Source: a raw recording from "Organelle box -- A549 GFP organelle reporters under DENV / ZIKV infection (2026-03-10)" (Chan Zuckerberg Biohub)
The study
Live A549 human lung adenocarcinoma cells, each well carrying one GFP-tagged organelle marker, were imaged in 3D every 6 h on a spinning-disk confocal in two uninfected wells, a Dengue-infected well and a Zika-infected well.

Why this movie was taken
It is one of 16 Zika fields (well D5) with this marker; the collection allows comparison with 16 Dengue and 29 uninfected fields. It was not chosen for what it shows and may be uneventful. Left panel: GFP-tagged G3BP1, a marker for stress granules, as a maximum projection that may not span the cells' whole depth (gamma 0.7, fixed contrast, brightest parts can saturate). Right panel: label-free phase of the same field, one plane, reconstructed from brightfield. There are only 4 frames, at 0, 6, 12 and 18 h after the first; filming began a few hours after virus was added, exact time and dose not given. 0.353 µm per pixel. No channel reports which cells are infected. Cells can move, divide or detach unseen between frames. No correction for bleaching, drift or focus was added. Fields of one well may overlap and are not independent replicates.

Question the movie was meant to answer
In a Zika-exposed well, does the distribution or brightness of G3BP1, or the cells' number and appearance in phase, change over 18 h, and if so in which cells and when?

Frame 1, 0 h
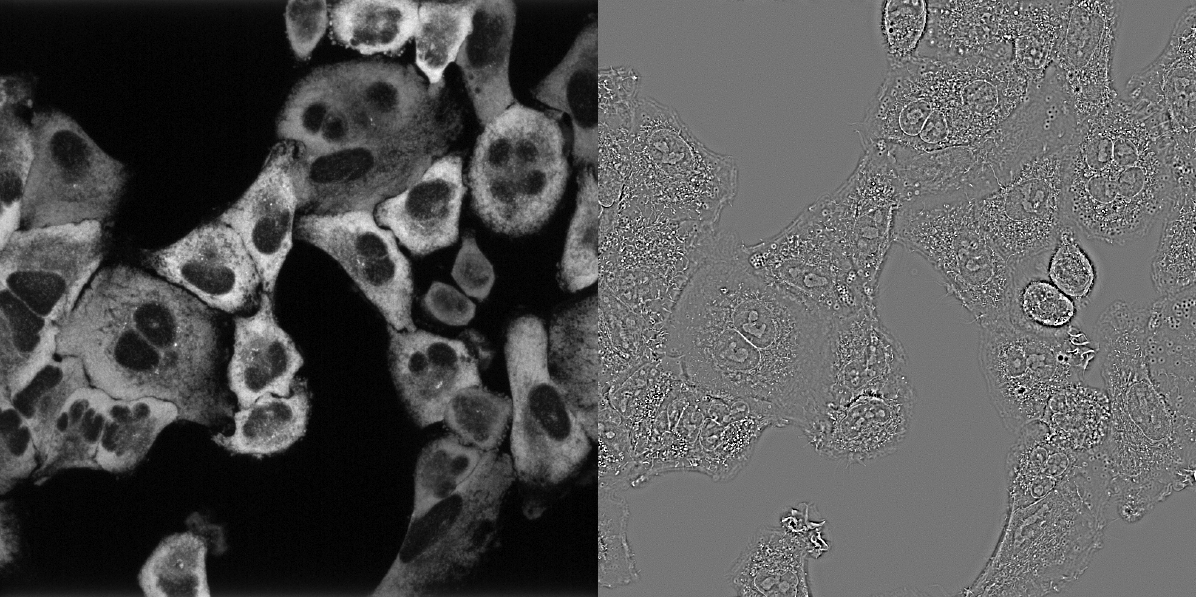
These A549 lung carcinoma cells carry GFP-tagged G3BP1, an RNA-binding protein that normally stays dispersed in the cytoplasm while ribosomes are busy translating. When translation initiation stalls, for example after PKR senses double-stranded viral RNA and eIF2α is phosphorylated, released mRNA lets G3BP1 condense into stress granules. In other work, Zika replicates on remodelled ER, often blocks granule assembly and can co-opt G3BP1, so a diffuse signal would not rule out infection.

At this first time point, a few hours after virus addition, the cells look largely unstressed by this measure: G3BP1 fills the cytoplasm and is excluded from the nuclei, with no large granules. Several cells carry a few tiny bright puncta beside or over the nucleus; these could be small G3BP1 assemblies or, for instance, autofluorescent vesicles. G3BP1 level differs between cells, being low in the broad, spread ones, probably through uneven reporter expression or cell thickness.

Most cells are attached and flat in phase, in groups bordering open substrate. Several have two or more nuclei or lobed nuclei, suggesting earlier failed divisions or fusion. Two small neighbours are rounded and refractile, either recently divided or detaching; one frame cannot decide, nor show who is infected.

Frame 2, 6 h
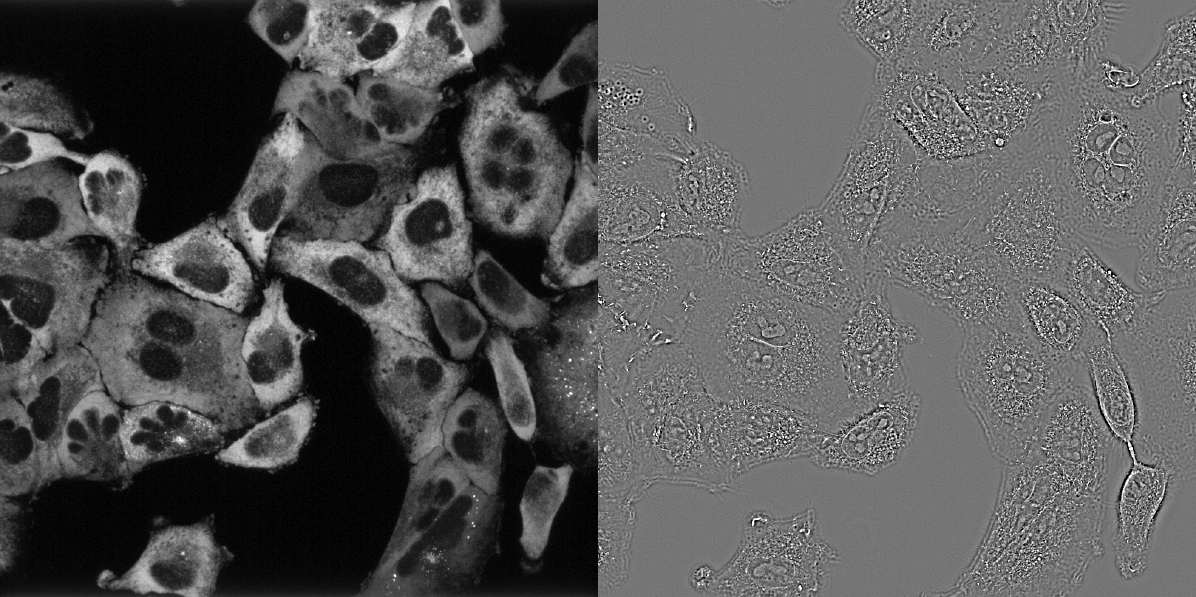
The population is still growing and spreading, but a few cells have begun to condense G3BP1. The two small rounded neighbours have probably flattened into the smooth, low-G3BP1 pair now wedged among the other cells, which favours recent division over the detachment I left open. Near them, the single elongated cell has been replaced by two slender cells joined by a thin refractile strand in phase, most likely daughters still linked by an intercellular bridge, though the division itself fell between frames.

G3BP1 stays diffuse and cytoplasmic in most cells, so there is no sign of a general translation arrest. Three cells now carry clusters of bright puncta, mostly about 1 µm or less: two broad, dim ones, at the right margin and in the lower group, and a smaller, brighter cell with a petal-shaped nucleus in the lower-left group, which has many fine puncta and one larger juxtanuclear patch. Such clusters are absent from uninfected fields at the same contrast, which argues against ordinary lysosomes or autofluorescence. In other work, A549 cells sensing double-stranded RNA activate RNase L, and G3BP1 then gathers in RNase L-dependent bodies, smaller and rounder than classical stress granules [PMC7008361]; that is a plausible identity, though small stress granules remain possible. None of the three cells looks rounded or dying, and nothing shows directly whether they are infected.

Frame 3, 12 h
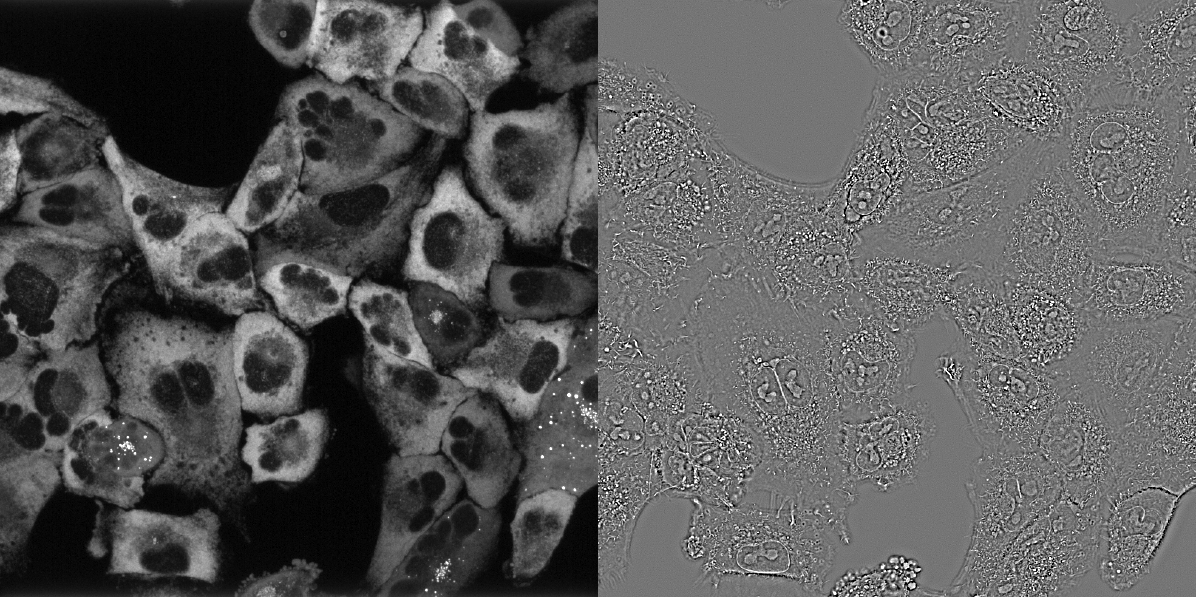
A minority of cells are concentrating G3BP1 into puncta while the rest keep it diffuse, so the response is cell by cell. The dim cells at the right margin and in the lower group kept their puncta, now brighter and more conspicuous. One of the smooth, low-G3BP1 pair has gained a small juxtanuclear cluster. A domed, dim cell at lower left carries a dense one; its petal-shaped nucleus in phase suggests it is the punctate cell of 6 h, now with fewer, larger puncta. Lysosomes or autofluorescence would be expected in uninfected cells too, and those do not show such clusters, so G3BP1 condensation is the better reading.

Lobed or indented nuclei are frequent, but uninfected A549 cells of this line have them as well, so nuclear shape alone does not point to infection. More telling are rounded juxtanuclear zones that nuclei cup: most hold less G3BP1 than the surrounding cytoplasm, but the slender cell bordering the upper gap has a patch brighter than its cytoplasm. In other work, Zika replication vesicles in A549 cells cluster on one side of the nucleus at the microtubule-organizing centre, as an aggresome [PMC13288479], which would fit; a crowded Golgi region could look similar.

The two slender cells' bridge is gone, so they have probably separated, and the upper one has spread flat. A blebbed, refractile cell has appeared at the lower edge, either spreading or injured. No widespread cell loss is visible.

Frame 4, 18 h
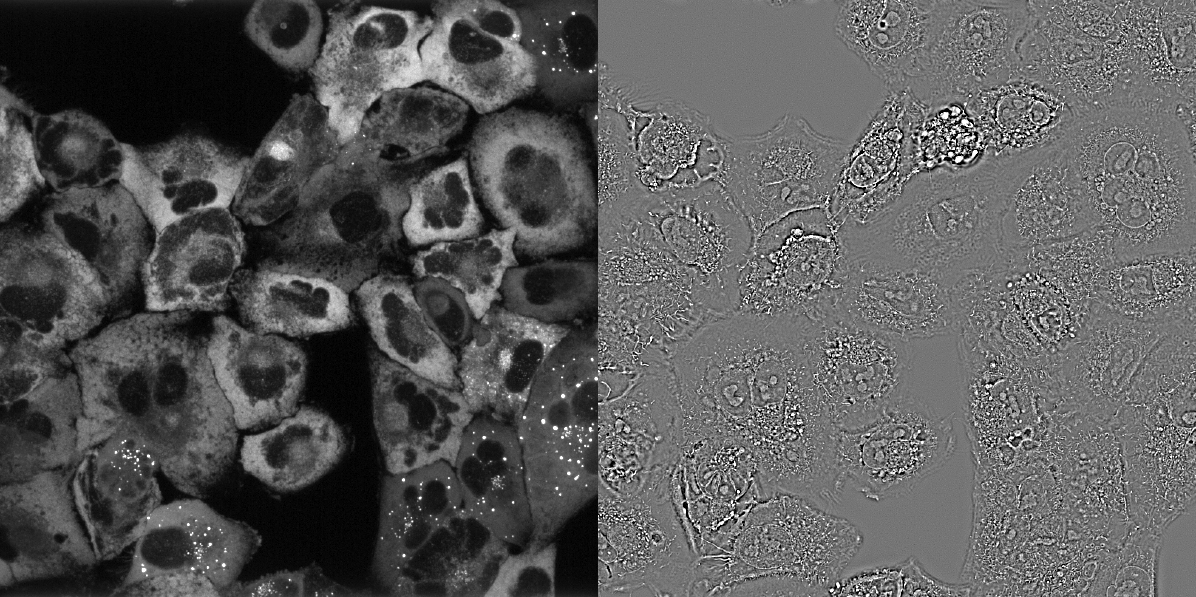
G3BP1 puncta now spread to many more cells, while others rebuild their cytoplasm around the nucleus. About nine cells carry puncta, including neighbours in the lower group that were diffuse at 12 h, cells along the lower edge and at the upper right margin, and the flattened former slender cell at right, which has a speckled cytoplasm, a juxtanuclear cluster and fine dots over the nucleus. Several of these cells were brightly diffuse before, so puncta are not confined to dim cells. The small dim cell has lost its puncta but shows a round body beside a curved nucleus; if it is the same cell, its puncta are reversible, as condensates would be.

In the slender cell bordering the upper gap, the brighter patch is now a compact mass of about 7 by 6 µm, in cytoplasm less than half as bright as before, suggesting G3BP1 has been drawn into it. Its neighbour and a cell further left have rounded perinuclear cores, packed with organelles and ringed by spaces that exclude G3BP1 and look smooth in phase, most simply large vacuoles. Zika's replication compartment or an aggresome would fit the cores, and in other work Zika makes large ER-derived vacuoles before a paraptosis-like death [PMC6971992].

Beside the slender cell, a shrunken, vacuolated, refractile body occupies the place of the spread cell with many nuclear lobes seen there until 12 h, which probably collapsed and died. Most cells remain attached. Without an infection marker, Zika's role in any one cell stays unproven.

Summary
G3BP1 normally stays dispersed in translating cytoplasm. Released mRNA can condense it into stress granules when initiation stalls, a response that Zika often blocks in other work. Here, G3BP1 was mostly diffuse and cytoplasmic at 0 h, with only tiny scattered puncta like those of uninfected cells. By 6 h cells had spread and probably divided, and three cells carried clusters of puncta about 1 µm or smaller: two broad and dim, one smaller and brighter. At 12 h puncta were brighter and present in a few others, while nuclei cupped rounded juxtanuclear zones. By 18 h about nine cells carried puncta, several of them brightly diffuse before, and the slender cell by the upper gap had gathered G3BP1 into a compact mass of about 7 by 6 µm. Nearby cells had rounded perinuclear cores ringed by G3BP1-free, vacuole-like spaces. One cell with many nuclear lobes was replaced by a shrunken, refractile body and had probably died, but the cell sheet stayed attached and filled in open substrate. Viral compartments, aggresomes or displaced organelles could explain the perinuclear changes.

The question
Largely answered at the level of the field. G3BP1 distribution changes in a growing minority of cells: three at 6 h, somewhat more at 12 h and about nine at 18 h, when perinuclear reorganisation and vacuole-like spaces are also clearest. Three uninfected fields from two wells show no such clusters at any time; another Zika field and a Dengue field do. The change therefore goes with virus exposure rather than with time in culture or imaging, although only one well per virus was filmed. Average GFP in cells falls about 19%, against 13–15% in the uninfected fields, so brightness itself changes little; redistribution is the main effect. GFP-bearing area grows from about 46% to 63% of the field. Uninfected fields expand proportionally more, but they began sparser, so slower growth is not shown. Phase shows one probable death at 18 h and no widespread loss. The movie cannot show which cells are infected or what the puncta are.

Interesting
First, bright puncta persist from 6 to 18 h in the right-margin cell, yet disappear between 12 and 18 h in a small dim cell. Their absence from uninfected wells makes ordinary lysosomes or autofluorescence unlikely. Their small, round form resembles RNase L-dependent bodies, which A549 cells make instead of stress granules in response to double-stranded RNA [PMC7008361], but ordinary stress granules also form in some Zika-infected A549 cells [PMC10830107]. I am confident about the puncta, not their identity. RNase L knockout cells, staining for TIA1 and LAMP1, and an inhibitor of translation elongation such as emetine, which leaves RNase L bodies intact, would help separate these.

Second, nuclei curve around rounded perinuclear zones, some G3BP1-rich and others poor, and by 18 h some are ringed by vacuole-like spaces. In other work, Zika replication vesicles in A549 cells cluster beside the nucleus as vimentin-caged aggresomes [PMC13288479], and Zika infection can produce large ER-derived vacuoles [PMC6971992]. I am fairly sure of the shape, unsure of the cause. Staining for dsRNA, NS3, vimentin, GM130 and an ER marker would test it.

Third, multinucleate or multilobed cells are present at 0 h and remain common, including one with about four nuclear profiles. Uninfected fields contain them too, so they are mostly a feature of this cell line rather than of infection; failed division or fusion could produce them. Frequent imaging with a histone marker would reveal their origin, and whether heavily lobed cells are more prone to die.

